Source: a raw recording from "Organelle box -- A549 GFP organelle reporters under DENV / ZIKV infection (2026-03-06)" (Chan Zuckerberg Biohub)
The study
Live A549 human lung adenocarcinoma cells, each well carrying one GFP-tagged organelle marker, were imaged in 3D every 6 hours on a spinning-disk confocal in two uninfected wells, a Dengue-virus well and a Zika-virus well. The collection allows organelles and cell state to be compared across conditions.

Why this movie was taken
It is one of 8 Zika fields for this marker, all from well D6; nobody chose it for what it shows. Left panel: GFP-tagged PEX3, a peroxisome marker, as a maximum projection that may not span the full cell depth. Right panel: label-free phase of the same field, one plane, reconstructed from brightfield. Only 4 frames, at 0, 6, 12 and 18 h after the first frame; filming began a few hours after virus was added, dose not given. 0.353 µm per pixel; fluorescence is reduced in size. GFP is shown with gamma 0.7 and fixed contrast; the brightest parts can saturate. No bleaching, drift or focus correction was added. No channel reports which cells are infected. Cells can move, divide or detach unseen between frames. Fields of one well may overlap and are not independent replicates.

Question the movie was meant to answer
Do the PEX3-GFP signal (amount, distribution) and the cells' appearance in phase change over 18 h in a Zika-virus-infected well, and if so, how and when?

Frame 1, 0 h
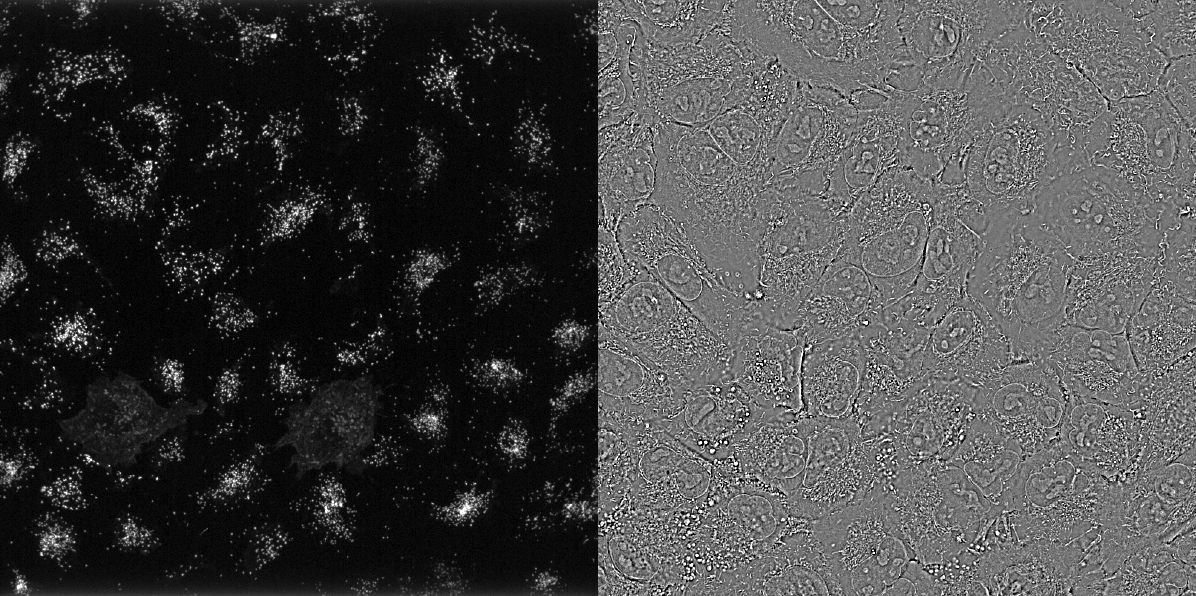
These A549 cells form a nearly continuous epithelial monolayer, and their peroxisomes are marked by PEX3-GFP. PEX3 sits in the peroxisomal membrane and docks PEX19, the carrier that delivers newly made membrane proteins. Peroxisomes break down very-long-chain fatty acids and hydrogen peroxide, help make ether lipids, and carry some of the antiviral adaptor MAVS. Zika replicates on remodelled ER membranes. In other work, flavivirus capsid proteins bound PEX19 and infected cells lost peroxisomes, although Zika capsid still reduced peroxisomes in A549 cells when that binding was abolished (PMC8874546). The experiment can therefore ask whether this population shrinks, disperses or clusters.

At this point, a few hours after virus addition, most cells keep many separate peroxisomes, seen as PEX3 puncta gathered mostly around or to one side of the nucleus, with fewer toward the edge. Their density varies from cell to cell, probably reflecting expression level, cell shape and depth. Two cells in the lower part of the field, about 75 µm apart with ordinary cells between them, instead show dim, diffuse signal out to their fine edge projections, with only faint specks. Mislocalised PEX3-GFP, autofluorescence or stress could explain it; infection is not required, since cells of the same look occur in an uninfected well. In phase, the cells are spread, with clear nuclear outlines and nucleoli; granules or vesicles crowd the cytoplasm of some. Widespread rounding is absent, so this is an early reference state, not an uninfected baseline.

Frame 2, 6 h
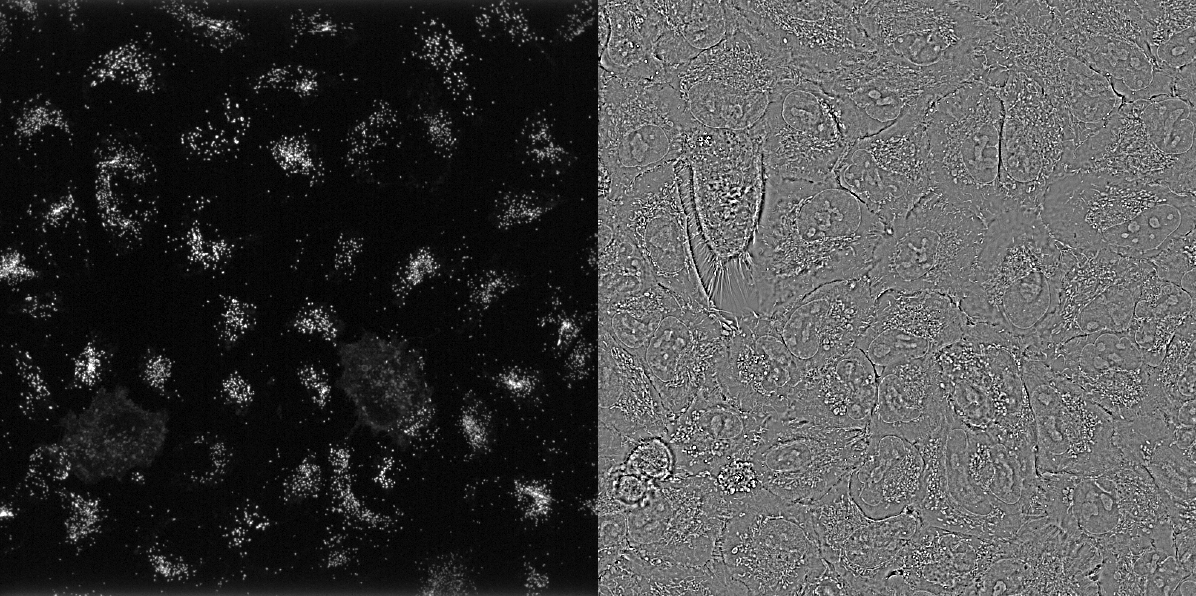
The peroxisome population persists through this interval. Nearly every cell still holds many separate PEX3 puncta, with no field-wide loss or spread of diffuse signal. In many cells the puncta look more tightly gathered beside the nucleus, with fewer strays between clusters. Peroxisomes ride microtubules, so changes in cell shape or inward transport could do this, but cell movement and the depth sampled by the projection could too.

The clearest change is in adhesion: in phase, one upper-left cell has narrowed to a thick-edged body trailing retraction fibres, and its peroxisomes form an arc that probably wraps the nucleus. That fits a migrating cell withdrawing its rear, or early detachment. Near the lower left, rounded bodies have appeared, possibly dying or mitotic cells. Neither event can be tied to Zika.

Two diffuse-signal cells, probably the same pair, remain spread and separate, which argues against a brief pre-lytic state.

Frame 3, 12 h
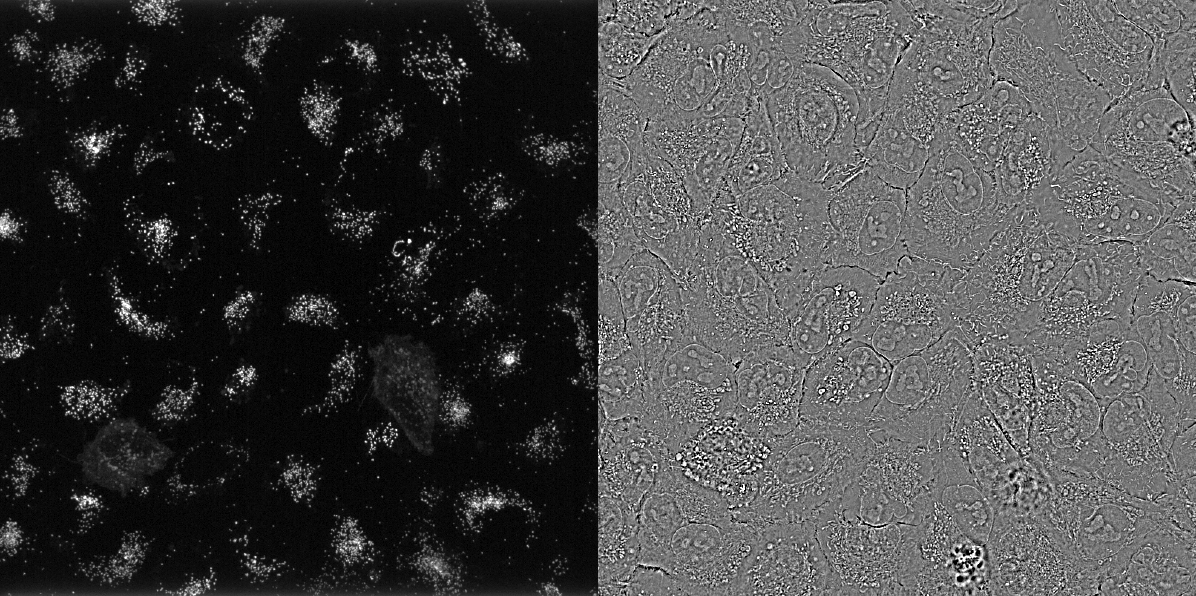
The peroxisome population again survives the interval. Most cells keep many discrete PEX3 puncta, some in compact juxtanuclear clusters and others in loose arcs or a ring around the nucleus. Total signal and puncta number stay within about 5% of the 6 h values. The modest tightening that appeared at 6 h neither reverses nor grows: most of the signal still occupies about 44% of the field, against 49% at 0 h. Layouts still differ widely between cells, which favours cell-by-cell rearrangement along microtubules over a coordinated collapse. One cell near the centre holds a bright curled structure about 4 by 6 µm with shorter rods beside it, perhaps elongated peroxisomes or chains of them, but a single cell is not a response.

The retracting cell is no longer recognisable, and spread cells occupy its place; it may have respread, or left while neighbours closed the gap.

Cell state shifts most in the two probable diffuse-signal cells. The lower-left one has lost about a quarter of its footprint, from roughly 700 to 530 µm², and is packed with coarse granules or vesicles in phase. The other has become narrower and keeps the coarse vesicles it already carried. This fits growing stress or vacuolation, although Zika cannot be assigned. Dark granular clumps nearby are probably dying cells or debris. Most of the monolayer remains spread.

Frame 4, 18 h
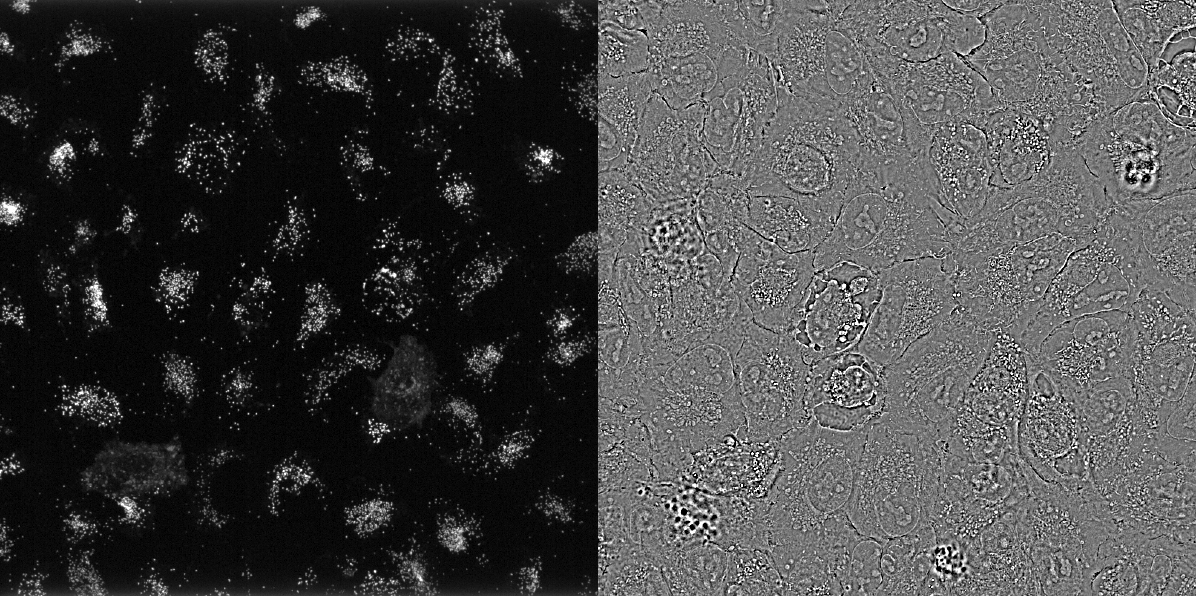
Peroxisomes still persist as discrete PEX3 puncta in most cells at 18 h; total signal and puncta number hold steady over this interval, so this field shows no population-wide loss, collapse or spread of diffuse signal. Clusters still range from compact to loose. The curl has gone, but thick elongated PEX3 bodies lie close by, probably in the same cell, so it may have reshaped or broken up.

Cell condition changes more. Near the centre, two adjacent cells, probably the pair that held coarse vesicles at 12 h, keep outlines roughly 30 µm across, but inside them the nucleus and organelles now form a compact, thick-edged mass. Large clear vacuole-like compartments separate this mass from the cell edge in both. A third cell, cut by the field's upper-right edge, looks similar. The central pair's peroxisomes remain punctate but are more dispersed, clearly so in the upper cell, and each cell carries roughly a quarter less PEX3 signal than before. That could be partial peroxisome loss, or displacement out of the imaged depth as vacuoles grow. In other cells Zika causes ER-derived vacuolation and a paraptosis-like death (PMC6971992), but these vacuoles' origin and the cells' infection status are unknown.

The two diffuse-signal cells are following a similar course. The lower-left one stays granular and about as small as at 12 h, while its probable partner, also packed with vesicles, has shrunk from about 600 to 470 µm². Dark clumps, probably dying cells or debris, are more numerous. With infected cells unmarked, none of this can be assigned to virus.

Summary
Peroxisomes break down very-long-chain fatty acids and hydrogen peroxide and carry some MAVS, an antiviral adaptor. PEX3 sits in their membrane and receives PEX19 with its membrane-protein cargo. Here, PEX3-GFP marks many separate peroxisomes, mostly beside or around each nucleus, in a nearly continuous A549 monolayer. That population persists from 0 to 18 h. Clusters tighten slightly by 6 h and stay so, but cells do not converge on one layout, so they are probably rearranging peroxisomes individually along microtubules.

Individual cell condition changes more. At 6 h one cell is narrowed and trailing retraction fibres, and rounded bodies appear at lower left. Two probable persisting cells with diffuse signal both become smaller, from about 700 to 500 µm², one mainly by 12 h and the other by 18 h. At 18 h two adjacent central cells hold a compacted mass of nucleus and organelles surrounded by large clear vacuole-like compartments, inside outlines of nearly unchanged size; they keep punctate peroxisomes but about a quarter less PEX3 signal. Most of the monolayer stays spread.

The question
Partly answered. Total PEX3-GFP signal stays within about 6% across the four times. Detected puncta fall 11% by 6 h and then hold level, while the area containing 90% of the signal falls from 49% to 43% of the field and stays there. There is no field-wide loss or dispersal. The 6 h shift is not clearly viral: of two other Zika fields one shows it and one does not, and one of three uninfected fields tightens similarly. Uninfected fields gain puncta, largely because they start with open gaps that cells fill; per cell-covered area they rise about 10 to 15%, against changes of −10, −12 and +7% in three Zika fields, too few and too unequal in crowding to decide. Phase appearance changes in a minority: the retracting cell and rounded bodies at 6 h, the shrinking granular cell and dark clumps at 12 h, and vacuolated cells and more clumps at 18 h. Coarse, high-contrast structures (clumps, rounded and vacuolated cells) grow in this field and one sister Zika field, less in a third, and not consistently in three uninfected fields. That is suggestive of virus but confounded by crowding. Infected cells are unmarked, and early change may predate 0 h; loss confined to a few infected cells could be missed.

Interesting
1. Two neighbours, and probably a third cell at the field edge, develop large clear compartments by 18 h, after coarse vesicles in the central pair at 12 h, while peroxisomes stay punctate. Cells with similar clear pockets occur in two other Zika fields at 18 h; none was recognised in three uninfected fields. This could be Zika-linked ER vacuolation, local spread, sister-cell fate or ordinary stress. The change is fairly certain; the cause is unknown. Test with frequent imaging, an ER or lysosome marker and viral-antigen staining.

2. Two cells show dim diffuse signal from 0 h and probably persist throughout. An uninfected well contains cells of the same look at all four times, so infection is not needed; they may be a variant subpopulation with mislocalised PEX3-GFP or few peroxisomes, or autofluorescent. The Zika-well pair shrinks, but two cells cannot show that virus is why. Test with spectral imaging and PMP70, catalase and PEX19 staining.

3. Dark granular clumps lie over or within spread cells, including one near the right edge at 12 h and one beside a nucleus at upper right at 18 h, where it coincides with a tight PEX3 cluster. Living cells might be engulfing dead neighbours, which would influence how much death remains visible. Confidence is low, since debris could rest on top. Test with 3D membrane and lysosome labelling plus a cell-death dye.

